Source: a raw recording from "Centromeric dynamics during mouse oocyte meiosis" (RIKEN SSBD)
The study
Confocal time-lapses of mouse oocytes in meiosis, on SUMO, PIAS ligases, Sgo2 and PP2A at centromeres, and on centromeric cohesion.

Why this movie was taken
It is one of a set of recordings of oocytes expressing tagged SUMO2, SUMO3 or UBC9. Going by the folder name, this oocyte expresses SUMO3 in its non-conjugatable (ga) form; other oocytes express conjugatable (gg) forms. Green is the tagged SUMO; magenta is not named for this set and is probably H2B-mCherry (chromosomes). Single merged panel, maximum projection of 10 planes 2.7 µm apart, so depth is lost. 0.085 µm per pixel, field 30 µm. 15 frames, about 9.41 min apart, 0 to 131.7 min; 2 are missing and black. It is one of two recordings in the session, probably consecutive parts. The stage at the first frame is not recorded, and no treatment is stated. Whole-field jumps are probably microscope re-centring. Smoothed, gamma 0.8, one fixed contrast per channel for this movie, so a weak channel can show mostly background; bleaching is uncorrected.
Question the movie was meant to answer (inferred): where is non-conjugatable SUMO3 in the oocyte relative to the chromosomes, and does this change over time?

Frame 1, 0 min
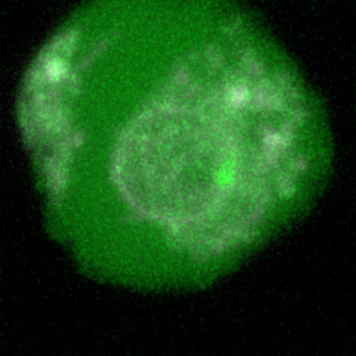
This mouse oocyte is probably still in prophase I arrest, with its large nucleus, the germinal vesicle, intact. The rounded body filling much of the field is about 27 µm across, which fits a germinal vesicle and is far too small for a whole oocyte of roughly 75–80 µm. Tagged SUMO3 fills this nucleus, while the surrounding cytoplasm is nearly dark at this contrast.

The chromatin, presumably marked by H2B-mCherry, is uncondensed. It forms a rim around a sphere about 10 µm wide, most likely the nucleolus, and spreads into neighbouring patches and a mass against the nuclear edge. This resembles a surrounded-nucleolus arrangement, known from fully grown oocytes. The brightest patches may be clustered pericentromeric heterochromatin.

SUMO normally joins target proteins through its C-terminal diglycine, and it can also bind SUMO-interacting motifs without a covalent bond. The ga form should keep only the second route, so the movie tests where SUMO3 goes without conjugation. Much of it looks diffuse in the nucleoplasm, with more over chromatin and one focus beside the nucleolus with little chromatin signal, possibly a nuclear body. On meiotic resumption, the envelope should break down, releasing this soluble pool while chromosomes condense.

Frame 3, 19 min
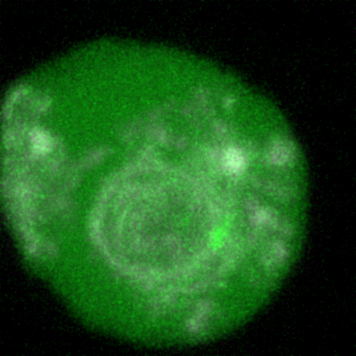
The germinal vesicle is still intact, so this oocyte has not reached envelope breakdown. SUMO3 stays inside a sharp nuclear border and the cytoplasm remains dark, as expected if the envelope still keeps the soluble pool in. The nucleus looks rounder than its earlier angular outline, perhaps because forces from the cytoskeleton deform the envelope, as known in other mouse oocytes.

Inside, the contents shift within minutes. A second chromatin-rimmed sphere, about 10 µm wide, stands clear beside the first at 9 min, then is no longer distinct at 19 min, when extra arcs lie within and around the first rim. The nucleus probably turned or its bodies moved, overlapping them in projection. This corrects the earlier reading: there are probably two nucleoli, and with so much chromatin away from them, a classical surrounded-nucleolus state is doubtful.

The SUMO3 focus stays against the first nucleolus, suggesting a stable body held there without conjugation. Chromatin patches rearrange, but no individual condensed chromosomes are evident.

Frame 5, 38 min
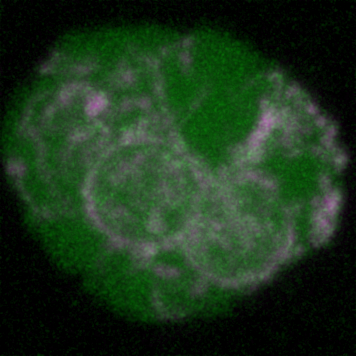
The germinal vesicle begins to lose its soluble SUMO3 between 28 and 38 min, before its border disappears. Nucleoplasmic SUMO3 falls by roughly two fifths, while the surrounding cytoplasm brightens slightly but evenly, even several µm from the nuclear edge. A rise outside matched to a fall inside fits leakage through the envelope, and argues against bleaching or a depth shift as the main cause. The average presumed H2B signal also barely changes. The cytoplasm stays faint because its much larger volume dilutes the protein.

The chromatin-rich patches lose SUMO3 relative to H2B, and the focus beside the nucleolus is no longer visible. The focus, stable until 28 min, has probably dispersed, although it could have left the imaged depth.

The envelope still holds most of the nuclear SUMO3 behind a clear border, so the germinal vesicle has not fully broken down. It stays deformable, pinching into two lobes at 28 min before becoming broader and irregular. Two chromatin-rimmed spheres now lie side by side, supporting two nucleoli. Chromatin is sharper, with strands and patches along the envelope, which suggests early condensation, but no separate chromosomes.

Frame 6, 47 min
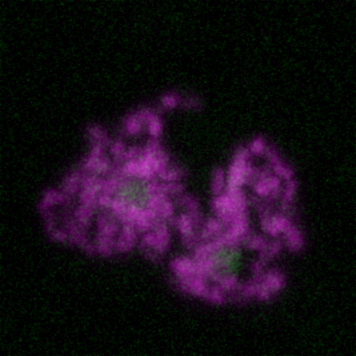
The germinal vesicle breaks down between 38 and 47 min, so this oocyte has resumed meiosis. The nuclear border is gone and SUMO3 has left the former nucleoplasm. The cytoplasm brightens again, faintly and evenly, as expected if the soluble pool has escaped into a volume roughly 20 times larger. This continues the leakage that began by 38 min.

The chromatin has drawn in from the envelope into two joined masses of thick, looped strands, together about 22 µm across. Its brighter presumed H2B signal fits condensation, though a depth change could add to it; separate bivalents are not yet resolved.

Some SUMO3 stays behind. It is clearest in two patches about 2–3 µm wide, one per mass and about 10 µm apart, close to the spacing of the two former spheres, so they are probably shrinking nucleolar remnants. A weaker, uneven signal also covers the chromatin strands, well above the nearby cytoplasm, and one strand is almost as bright as the patches. Most of this non-conjugatable form was therefore soluble or loosely held, but a minority remains on chromatin, presumably by non-covalent binding.

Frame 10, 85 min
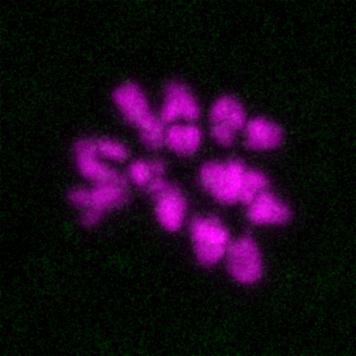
The oocyte has moved into prometaphase I, about 40 minutes after envelope breakdown, and its chromatin has condensed into compact bivalents. At 56 min the two masses are drawing together into thicker strands that are still tangled, about 19 µm across. By 85 min they have resolved into roughly fifteen distinguishable bodies, mostly about 3 µm wide, with brighter presumed H2B. Mouse oocytes have 20 bivalents, so some probably overlap in projection. Condensin-driven compaction probably underlies this, but the unrecorded stretch hides when separation happened.

The bivalents are spread over about 20 µm and are not aligned into a plate. Early spindle microtubules may be pushing them apart, as known in other mouse oocytes, but no spindle is labelled here.

SUMO3 leaves the chromatin gradually rather than all at once. The two patches are barely detectable at 56 min and gone by 85 min, which fits disassembling nucleolar remnants. The tangled strands still carry SUMO3 at 56 min, at roughly a tenth of the starting nucleoplasmic level. By 85 min only a very faint trace, about 3%, remains on the bivalents, clearest on some of the brightest, with no sharp spots that would suggest centromeres. Slow release of a loosely bound pool would explain this, although bleaching could contribute.

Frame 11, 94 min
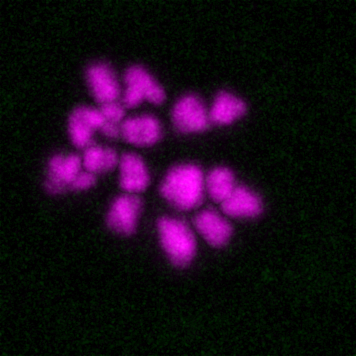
The bivalents continue through prometaphase I, becoming more compact and separate but not aligning. Connected or looped chromatin at the crowded side of the group has shortened into blunt bodies, and a fused mass opposite has separated into a large bright body and a smaller neighbour. About sixteen bodies are now distinguishable. The brightest, nearly 4 µm wide, may be two overlapping bivalents. Continued condensin-driven compaction probably contributes, though rotation could also make bivalents look shorter or better separated.

The whole group shifts by about 3 µm, which could be re-centring or drift. Beyond that shared shift, bivalents move only about 1–2 µm relative to one another and still span about 19 µm. Early microtubule contacts probably jostle them without yet gathering them onto a plate; neither spindle nor kinetochores are labelled.

The faint trace of non-conjugatable SUMO3 on the bivalents weakens slightly, with no distinct spots at likely centromeres, so chromosome compaction brings no visible re-recruitment.

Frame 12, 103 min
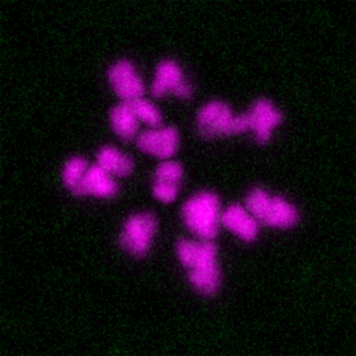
Still in prometaphase I, the bivalents are spreading outward rather than gathering. After discounting a shared shift of about 2 µm, they move roughly 1–2 µm relative to one another. The group grows from about 19 to 21 µm across, and the space between the upper right pair and the bright body below it widens from about 2.5 to 4 µm. In other mouse oocytes, microtubules first form a spherical spindle, and chromosomes move along its surface toward an equatorial belt (PMC12457643). The opening interior fits that, but with no labelled spindle, rotation of the group in projection is an alternative.

Bivalent shapes are also clearer: the far right member of the pair becomes cross-like with a thin arm reaching its neighbour, and a central block now shows two lobes. Homologues held by chiasmata take such forms, so turning or further compaction probably exposes them; the apparent arm contact may be only overlap.

The trace of non-conjugatable SUMO3 on the chromosomes continues to fade and now hardly stands out from the cytoplasm.

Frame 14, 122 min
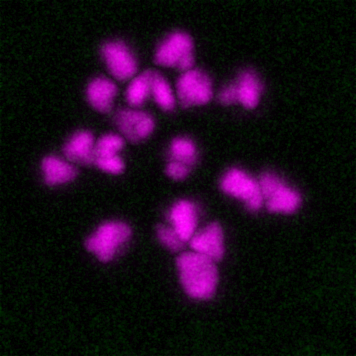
The bivalents keep spreading through prometaphase I, and the group widens from about 21 to 23 µm, with most of that gain by 113 min. They are also separating individually: about eighteen bodies are now distinguishable, close to the expected 20. The bright body near the lower edge resolves into a narrower bivalent with two flanking ones, supporting the idea that it was several in overlap.

Around a single two-lobed bivalent, space opens to roughly 2–4 µm on most sides, leaving the rest as an irregular ring. This strengthens the case for outward pushing by a growing microtubule mass, and might be an early chromosome belt seen along its axis. The very weak soluble SUMO3 is also slightly lower among the bivalents than several µm outside the group, as it would be if a spindle region were excluding it. With no labelled spindle and depth lost, the bivalents could equally be spread over a sphere.

The thin arm at the upper right loses contact with its neighbour by 122 min, so that contact was probably only overlap. One bivalent forms a clear arch of two bright arms, perhaps homologues joined at a chiasma.

Non-conjugatable SUMO3 is now close to undetectable on chromosomes.

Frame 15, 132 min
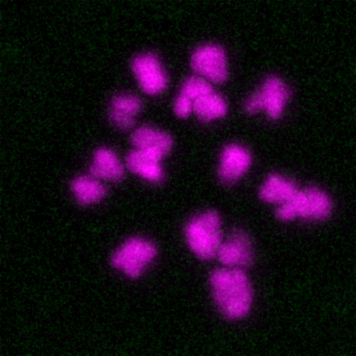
The bivalents spread little further as a group but keep rearranging, so prometaphase I is still under way about 85–95 minutes after envelope breakdown. After a shared shift of nearly 3 µm is discounted, most move about 1 µm or less, and the group spans 23–24 µm. The main exception is the central two-lobed bivalent, which moves about 2 µm toward the ring and now looks like one compact body, probably because it turned. This leaves an interior gap of about 5 µm, strengthening the case for a belt around a microtubule mass, although a tilted sphere of bivalents remains possible.

The arch-shaped bivalent now overlaps its round neighbour, and the lower flanking body merges with the bright one, so fewer bodies are distinguishable through overlap rather than fusion.

The recording ends before alignment. Non-conjugatable SUMO3 has gone from filling the nucleus to a weak, dispersed cytoplasmic pool, with at most a barely measurable trace on chromosomes and no visible return to them; the missing conjugation site may explain this, but that needs comparison with the gg form.

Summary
This mouse oocyte resumes meiosis and reaches prometaphase I. From 0 to 28 min its germinal vesicle holds a soluble SUMO3 pool, while uncondensed chromatin rims two probable nucleoli and spreads elsewhere in the nucleus. By 38 min nucleoplasmic SUMO3 has fallen by roughly two fifths and the cytoplasm has brightened slightly, although the nuclear border persists. The envelope breaks down between 38 and 47 min, and SUMO3 disperses into the much larger cytoplasm. The chromatin, presumably marked by H2B, draws into two joined masses of looped strands. Each has a SUMO3 patch that is barely visible at 56 min and gone by 85 min, and weaker SUMO3 on the chromatin itself fades more gradually.

Condensation, probably driven by condensins, yields about fifteen distinguishable bodies by 85 min and about eighteen of the expected 20 bivalents by 122 min; the frames at 66 and 75 min are missing. The bivalents spread from about 19–20 to 23–24 µm and form an irregular ring by 132 min, possibly pushed outward by unlabelled spindle microtubules. Recording ends before they align on a plate.

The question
Non-conjugatable SUMO3 does change location. At 0 min it fills the nucleus, with more over chromatin and a bright focus beside one nucleolus. At 38 min it is dimmer, with no visible focus, and some has reached the cytoplasm. At 47 min it remains in two patches, probably nucleolar remnants, and unevenly on chromatin. The chromatin signal is roughly a tenth of the starting nucleoplasmic level at 56 min, about 3% at 85 min, and close to undetectable by 122–132 min. No distinct centromeric spots appear.

This suggests that most was soluble and the rest only loosely bound. Companion recordings support a role for conjugation: about 38 min after the first frame without a nuclear border, chromatin keeps about 3–4% of the nuclear level in three ga oocytes, but about 15% in one oocyte with conjugatable SUMO3. Few oocytes were compared, expression may differ, centromeres are unlabelled, and bleaching is uncorrected, so the role of conjugation remains provisional.

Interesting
1. SUMO3 falls in the nucleus and rises in the cytoplasm between 28 and 38 min, before the nuclear border disappears. The envelope probably becomes leaky before it breaks down. Confidence is moderate to high, since the two changes match and another ga oocyte shows the same step, but the cytoplasmic signal is weak. Faster stacks with inert nuclear proteins of several sizes and a labelled envelope would test it.

2. Non-conjugatable SUMO3 forms a chromatin-poor focus beside a nucleolus, which is lost by 38 min. In two oocytes with conjugatable SUMO (SUMO3 or SUMO2), brighter and more numerous foci occur, and a discrete SUMO body remains after envelope breakdown. Non-covalent binding may thus suffice to enter such a body, while conjugation helps it last. The focus is clear, but its identity is uncertain; endogenous PML bodies are reported absent from mouse oocytes (PMC9194678). Co-labelling coilin, SC35 and nucleolar proteins, plus a SUMO3 mutant unable to bind SUMO-interacting motifs, would test this.

3. The bivalents move outward and leave an interior gap of about 5 µm by 132 min. A growing microtubule mass may arrange them into a belt before alignment, as described in other mouse oocytes (PMC12457643). Soluble SUMO3 also becomes slightly lower within the group than outside it, as if a spindle region excluded it. Confidence in the spreading is fairly high, but low to moderate in the cause, since rotation in projection could contribute. Three-dimensional tracking with labelled microtubules and kinetochores, with and without nocodazole, would separate these.

